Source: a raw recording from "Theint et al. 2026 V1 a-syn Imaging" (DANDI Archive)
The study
Thy1-jRGECO1a mice were injected in primary visual cortex (V1) with alpha-synuclein pre-formed fibrils, which seed aggregates like those of Lewy body dementias, or with a control solution. They were imaged awake through a cranial window over the following months, to ask how this pathology affects spontaneous and visually evoked neuronal activity.

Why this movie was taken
It is one of many recordings in the collection, not chosen for what it shows. Head-fixed mouse 342, 4 months after injection, upper layers of V1, 87 µm deep; the file does not say which injection it got. Two-photon imaging of jRGECO1a, a red calcium indicator that brightens when neurons and their processes fire; aggregates are not reported. Left: fluorescence. Right: rise above each pixel's 30th percentile, 0% black to +97% white; faint flickering grain is photon noise. By protocol, gratings in one of 8 directions were shown for 1 s with 3 s of gray between; onsets and directions are not in the file. Each of 150 frames averages 4 raw frames (0.4 s), covering 0 to 59.6 s of a longer recording. Pixels are 1.1 µm. Frames were aligned and smoothed; motion in depth remains.

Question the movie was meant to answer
Which cells or processes change in calcium signal while gratings are shown, when, and how strongly?

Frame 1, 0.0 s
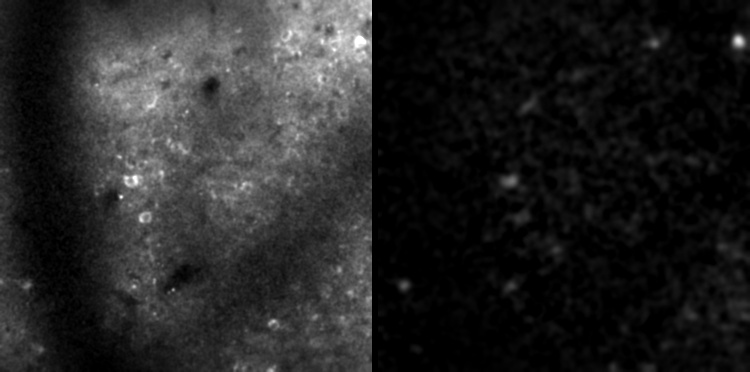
Awake visual cortex is mostly quiet here, with a few neurons carrying raised calcium. At 87 µm, probably near the layer 1/2 border, the tissue combines scattered cell bodies with dense neuropil, the felt of dendrites and axons behind the diffuse glow. Several neurons appear as rings because jRGECO1a fills the cytoplasm and largely spares the nucleus. The broad dark bands are probably shadows of surface vessels, and the small dark gaps are likely vessels in cross-section or unlabelled cells. Some compact bright puncta may be indicator held in lysosomes, known for these mice (PMC6181368), so resting brightness alone does not mean firing.

When a neuron spikes, voltage-gated channels admit calcium, which jRGECO1a reports within tens of milliseconds. In anesthetized Thy1-jRGECO1a mice the signal then halves in only 110 to 180 ms (PMC6181368), so a brief burst can fade within one or two of these 0.4 s frames. In mouse V1, each grating direction usually drives a sparse, intermingled subset of cells. The experiment asks whether seeded alpha-synuclein alters that firing; this mouse's injection is unknown.

Now one cell in the upper tissue, at the edge of the field, is clearly elevated, the ring-shaped pair beside the large vessel moderately so, and a short oblique process weakly. The neuropil shows no shared rise. Without stimulus times, this could be spontaneous firing or a decaying visual response.

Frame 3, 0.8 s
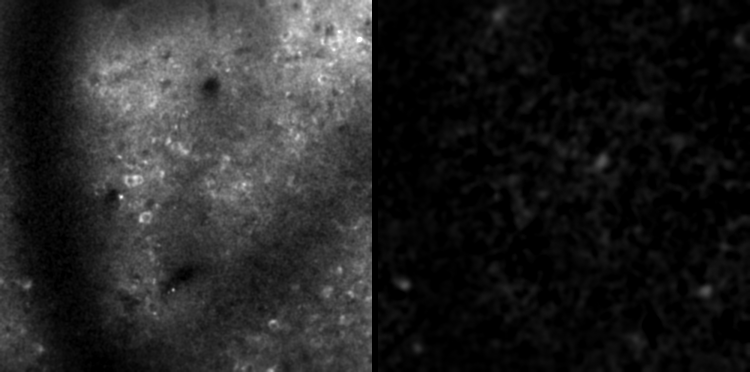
The active neurons are clearing calcium, and no larger group has been recruited. The bright cell in the upper tissue fades to about half by 0.4 s and is nearly at baseline by 0.8 s. That fits a burst that ended around the start of the movie, with pumps and exchangers removing calcium as the indicator releases it. The ring-shaped pair quiets sooner, and the oblique process lasts only until 0.4 s.

Two other cells peak in between: a triangular soma on the far side of the large vessel, already weakly raised at 0.0 s, and a soma in the central tissue above the ring-shaped pair. Their brevity suggests few spikes, since this indicator is fast enough for a short burst to show in a single frame.

By 0.8 s only faint spots remain, too weak to call firing. These staggered, scattered signals without a neuropil rise look more like sparse spontaneous activity than a shared grating response, but a weak response in a few tuned cells remains possible.

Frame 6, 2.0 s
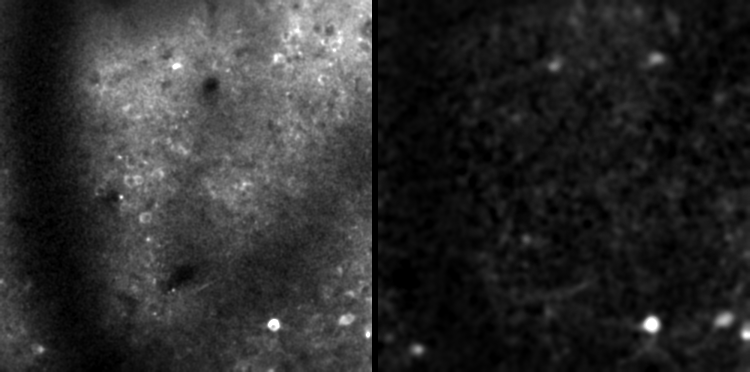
A handful of neurons now fire strongly and close together in time, ending the lull. The soma above the ring-shaped pair, briefly active at 0.4 s, leads at 1.2 s and loses about two thirds of its signal by 1.6 s, as expected of this fast indicator after a short burst. By 1.6 s three somata across the broad oblique vessel shadow brighten together, with one compact cell body in the upper tissue. The strongest, only faintly raised at 1.2 s, reaches the display ceiling and stays there at 2.0 s with its dark nucleus visible, so it probably keeps spiking while its neighbour and the upper cell decline. A second upper cell, weakly raised at 1.6 s, strengthens at 2.0 s, and a cell beyond the large vessel joins.

A long thin process near the oblique vessel shadow lights up faintly. It is a different one from the short oblique process seen earlier, probably a dendrite or axon carrying its own activity. The neuropil brightens by about 7% across the field. Such a shared, abrupt rise fits a grating onset around 1.2 to 1.6 s better than the earlier activity did, but a spontaneous population event remains possible.

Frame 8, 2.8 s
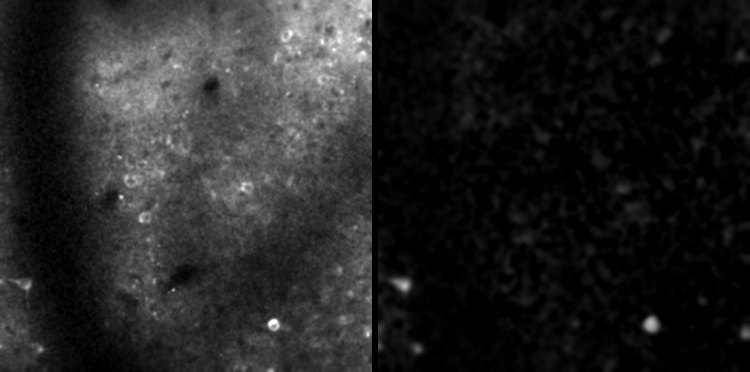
The group that fired together is now shutting down one cell at a time. The strongest soma stays at the display ceiling at 2.4 s and is only partly dimmed by 2.8 s, so it probably spiked longest. Its neighbour has returned to baseline, and the cell at the edge of the field is fading. The two upper cells drop out in turn, one by 2.4 s and the other nearly so by 2.8 s. The thin process and the neuropil rise are gone too. This fits a 1 s grating ending around 2.2 to 2.6 s, but a spontaneous burst running down would look similar.

Activity beyond the large vessel is later. One cell there peaks at 2.4 s, when the others are already falling, and keeps about a third of its signal at 2.8 s. That fall is no faster than the indicator allows, so it may be a slightly delayed member of the same response. The triangular soma and its process, last active at 0.4 s, light up again at 2.8 s as the first group clears, so its firing is not tied to theirs.

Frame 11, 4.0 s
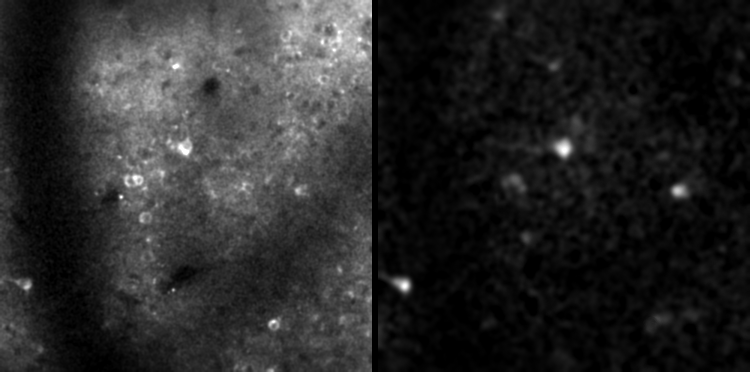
A differently composed set of neurons becomes active as the earlier group finishes clearing calcium. The strongest soma of that group fades steadily and is nearly at baseline by 4.0 s. At 3.6 s, weak signals appear in small spots around the ring-shaped pair and along a thin process beside the large vessel. By 4.0 s the soma above the pair, which led at 1.2 s, jumps again from near baseline to almost the display ceiling, and another rises at the margin of the oblique vessel shadow. Such steep rises suggest short spike bursts. The pair itself brightens only weakly and its rings sharpen, so focus may contribute there.

The triangular cell beyond the large vessel has stayed high since 2.8 s, which points to sustained firing.

If a grating did start near 1.2 to 1.6 s, 4.0 s falls in the gray period, making these new events probably spontaneous or a late after-effect of the stimulus. That the same soma also fired just before the first group supports activity that is not simply stimulus-driven. Alternatively, that onset guess is wrong.

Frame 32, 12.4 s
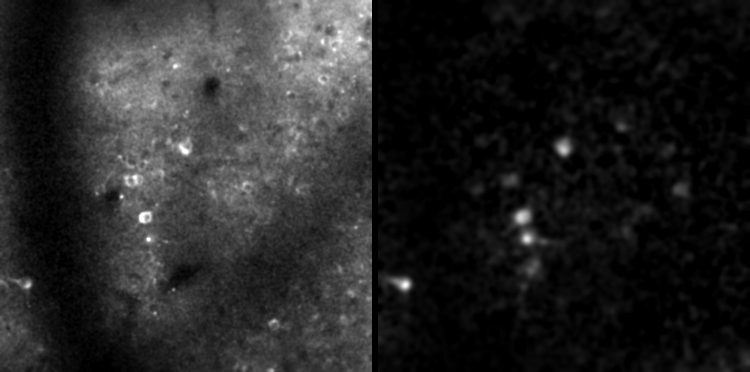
The group across the oblique vessel shadow fires twice more, each time 4 s after the last, with other cells active in the gaps. The strong soma rises steeply at 5.6 s and holds to 6.4 s, together with its neighbours, an upper-tissue cell and a field-wide neuropil rise; the same group returns at 9.6 to 10.4 s. With the first response at 1.6 s, that spacing matches the stimulus cycle, so grating-driven input is now the best explanation.

The other cells follow a looser schedule. The soma above the ring-shaped pair stays strong from 4.0 to 5.2 s, declining at 5.6 s. Two small bodies well below the pair, one with a thin process, brighten at 6.8 to 7.6 s, and the triangular cell at 7.6 to 8.0 s. The pair peaks at 8.0 s, then at 8.4 s the upper soma reaches the ceiling with the ring-shaped cell below the pair; all lose about half or more by 8.8 s, as expected after a burst. By 12.0 s the upper soma, pair, ring below and triangular cell are raised again. The pair now fades, while a small body with a thin process lights up below, probably a neurite or a cell grazed by the focal plane.

These rises fall mainly between gratings, so they may be late responses or spontaneous bursts.

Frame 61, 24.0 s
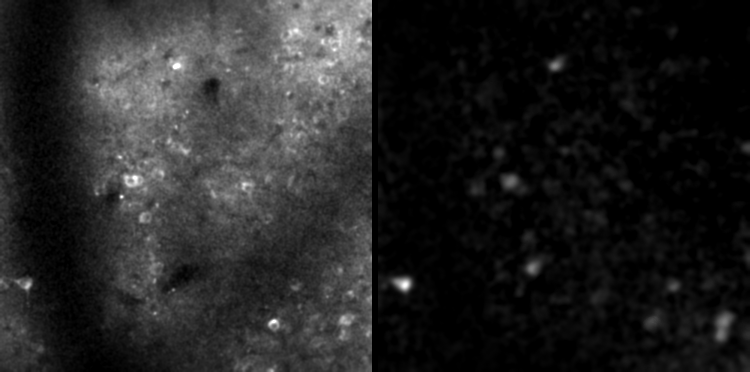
The strong soma keeps its 4 s appointments, but from 16.8 s it stays active between them. At 13.6 to 14.4 s it fires with an upper-tissue cell, and the cell beyond the large vessel is almost at the ceiling from 14.0 s. At 16.8 s it starts early, then joins the broadest event so far at 17.6 to 18.4 s, when two upper bodies, the soma above the ring-shaped pair and the neuropil rise together. This time it lingers high to 20.0 s and sinks to a trough at 21.2 s before rising again at 21.6 to 22.0 s with cells at the edge of the field. A passing increase in excitability could explain the extra firing.

A compact upper-tissue body and the short process beside it stay raised through 22.0 s, probably one neuron's activity or neurites grazed by the focal plane. At 22.8 s the whole field darkens for about one frame, vessel shadow included, so a brief brightness or depth shift probably deepens that lull.

The ring-shaped pair then brightens, reaching the ceiling at 23.6 s and losing more than half its signal by 24.0 s, with the triangular cell strong throughout. That is again about 2 s after the strong soma. The soma above the pair, bright at 12.4 and 18.4 s, stays near baseline, so the late group changes members.

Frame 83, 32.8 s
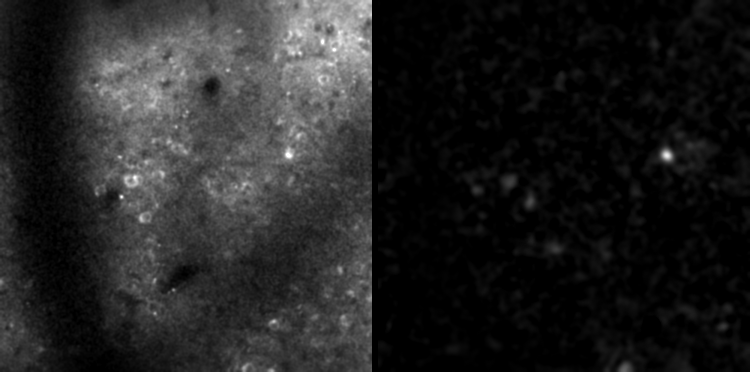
Two more 4 s cycles pass, and each ends with activity spreading to cells near the large vessel. From 25.6 to 26.4 s the strong soma, its edge-of-field neighbours and an upper cell rise with the neuropil, and the cell beyond the large vessel follows at 26.4 s. As they fade, the ring-shaped cell below the pair flares at 26.8 s, with two bodies and a thin process further below.

The next cycle repeats the order. Across the oblique vessel shadow, one soma is bright at 28.8 s and fading at 29.2 s; the familiar strong soma then reaches the ceiling with cells at the edge of the field and a neuropil rise. It holds through 30.4 s and is about half gone by 30.8 s. Two small bodies well below the pair appear at 30.8 to 31.2 s, one with a thin process, while neuropil elsewhere falls back after its rise. Their signals outlast several frames, so real firing is likelier than a focus change. The pair then stays high at 32.0 to 32.4 s but drops by 32.8 s, as a compact body across the tissue, faint just before, flares.

The strong soma and the pair again peak about 2 s apart, as grating-driven cells and cells active during gray would, though spontaneous bursts remain possible for the pair.

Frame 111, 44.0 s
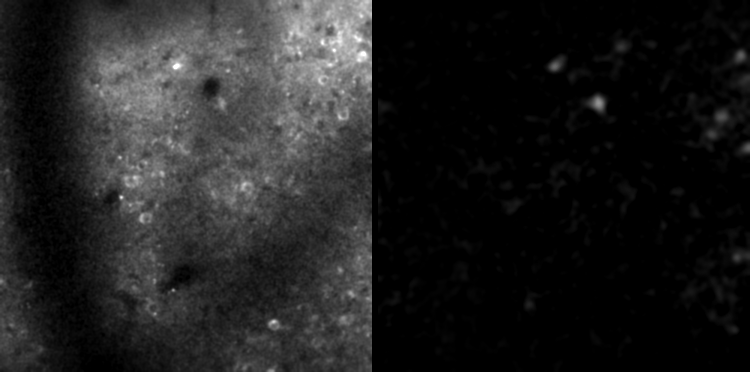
Three further cycles bring the strong soma back on time, while the cells between gratings keep changing. It fires from 33.6 to 34.4 s, from 37.6 to 38.4 s and from 41.6 to 42.4 s, each time with a neuropil rise that suggests shared input, and reaches baseline by 44.0 s. The cell beyond the large vessel joins strongly only in the first of these, nearing the ceiling at 34.4 s, so its drive varies with the individual grating, as direction tuning would predict.

The late activity follows two courses. At 34.8 to 35.6 s two small bodies well below the ring-shaped pair and the process above one of them light up, and the soma above the pair nears the ceiling. That soma and the triangular cell are bright again at 37.2 s, just before the strong soma rises. In the next cycle the soma above the pair reaches only about half its former signal at 40.0 s, and the triangular cell peaks near the ceiling at 40.8 s and clears by 42.4 s.

Upper-tissue cells follow. The compact body that flared at 32.8 s does so again at 42.4 s, low by 42.8 s. Another peaks at 42.8 to 43.6 s and is now about half dimmed, while a cell beside the small dark gap has just lit up.

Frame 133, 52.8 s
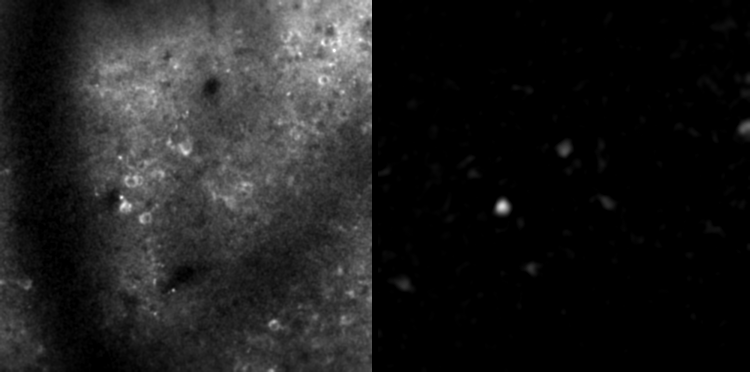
The two neighbourhoods again hand activity over about 2 s apart. The strong soma across the oblique vessel shadow fires at 45.6 to 46.4 s with an edge-of-field neighbour near the ceiling, and the cell beyond the large vessel follows, strongest at 46.4 s. Next cycle it nears or reaches the ceiling at 49.6 to 50.4 s with edge-of-field cells, the upper compact body and a broad, weak neuropil rise, but the cell beyond the vessel stays low. The strong soma is about half dimmed by 50.8 s and near baseline by 52.0 s, as expected when firing stops. The neuropil rise, gone by 50.8 s, probably reflects shared input, though a small brightness or focus change could add to it.

At 51.2 s the ring-shaped pair and a soma just below it brighten. The pair peaks at 51.6 s and has largely faded at 52.0 s, but the lower soma stays near the ceiling and remains strong at 52.8 s. This divergence between close neighbours argues for sustained spiking over focus drift alone. The soma above the pair is only weakly raised.

The strong soma thus keeps its place in the 4 s rhythm, which favours grating locking. The selective cell beyond the large vessel suggests that some neighbours respond to only some directions.

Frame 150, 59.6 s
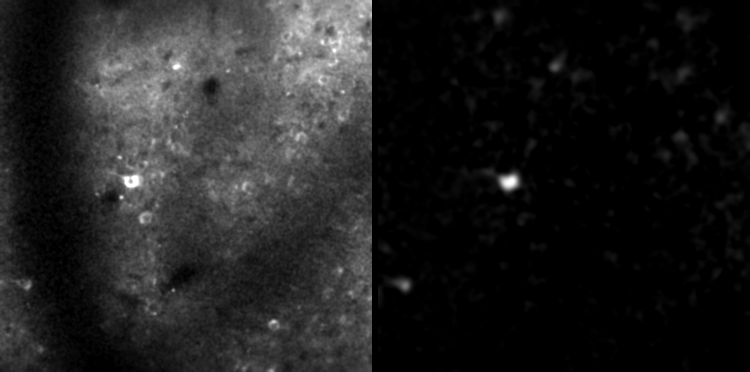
V1 ends the movie with two more handovers between its neighbourhoods. The strong soma fires at 53.6 to 54.4 s with upper-tissue bodies; at 54.4 s the ring-shaped cell just below the pair is already at the ceiling, and it flares again at 56.4 s. At 55.6 s a soma further below fires with fine branches above it, probably its dendrites, and clears by 56.8 s. After a quiet moment at 57.2 s, the strong soma across the oblique vessel shadow rises from 57.6 to 58.4 s with two upper-tissue compact bodies, the cell beyond the large vessel and a weak, broad neuropil rise, which suggests shared input. By 59.2 s most have cleared, but one compact body lingers.

The ring-shaped pair then brightens, at least one member reaching the ceiling by 59.6 s, with the triangular cell weakly raised. The pair's rings were already sharp at 57.6 s without a rise, and the ring just below is low at 59.6 s, so spiking explains this better than focus.

The strong soma's last rises, starting at 53.6 and 57.6 s, are one 4 s cycle apart, favouring grating locking. The ring-shaped cells vary between cycles, so they may respond to grating offset, to particular directions or spontaneously in gray. No synuclein effect can be read from this recording.

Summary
V1 neurons fire when synaptic drive brings them to threshold. Calcium enters with each spike, jRGECO1a brightens, and in other Thy1-jRGECO1a mice the signal halves within 0.2 s once firing stops (PMC6181368), so slower fades here probably include continued spiking. A sparse set of upper-layer cells does this in a steady rhythm. The strong soma across the oblique vessel shadow brightens every 4.0 s, 15 times from 1.6 to 57.6 s, matching the stimulus cycle. Each rise lasts roughly 1.2 to 1.6 s, except for irregular activity from about 16.8 to 21 s. Edge-of-field neighbours and an upper-tissue cell share the rhythm, and the neuropil rises about 6% every cycle. Overall match of the static tissue pattern does not follow the cycle, and the strong soma's ring stays visible when quiet (12.4, 59.6 s), so focus drift is an unlikely cause. A second group, the ring-shaped pair, the bodies below it and the triangular cell, fires mostly 1 to 2 s later with changing members (8.0, 23.6, 51.6, 59.6 s).

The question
Largely, for timing. The strong soma and one edge cell respond in every cycle, the soma often at or near the +97% ceiling, with weaker peaks near 42 and 54 s; their true size is hidden at the ceiling. In 14 of 15 cycles the dark vessel shadow brightens slightly one frame before the strong soma rises, and averaged over cycles it drops back about 1.6 s later. At first this is equal in dark and bright tissue, and a black-screen recording of this mouse lacks the 4 s cycle. It is probably stray screen light, which places the gratings at the strong soma's rise and the pair in gray. The cell beyond the large vessel is selective: strong at 2.4, 14.4, 26.4, 34.4, 46.4 and 58.4 s, much weaker in the other cycles. No synuclein effect can be judged from one mouse whose injection is unknown.

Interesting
1. The strong soma rises in every cycle, although one of eight directions is shown each time. It may be broadly tuned or respond to luminance or contrast change. Locking is fairly certain, the reason is not. Aligning trials to direction, and adding blank and luminance-matched trials, would test this.

2. The cell beyond the large vessel repeats its pattern of strong and weak responses eight gratings later (correlation 0.89). A fixed order of directions and a tuned cell would explain this, but only seven pairs of cycles can be compared. The stimulus log would settle it.

3. The pair's activity centres about 2 s after the strong soma, probably more than 1 s after the grating ends, late for a simple offset response. Mouse V1 shows delayed reactivation lasting about 2 s after brief flashes, but its field potential was not evident beyond 200 ms flashes (PMC4537103), so spontaneous or slower tuned firing remains possible. Varying grating duration would help.

4. From about 16.8 to 21 s, the strong soma starts early and stays irregularly active, with the largest neuropil rise at 17.6 to 18.4 s and a slightly poorer match of the tissue pattern. A running bout could do both, since locomotion raises excitatory responses in V1 (PMC5030095). This is one episode, so confidence is low. Pupil and running records would test it.

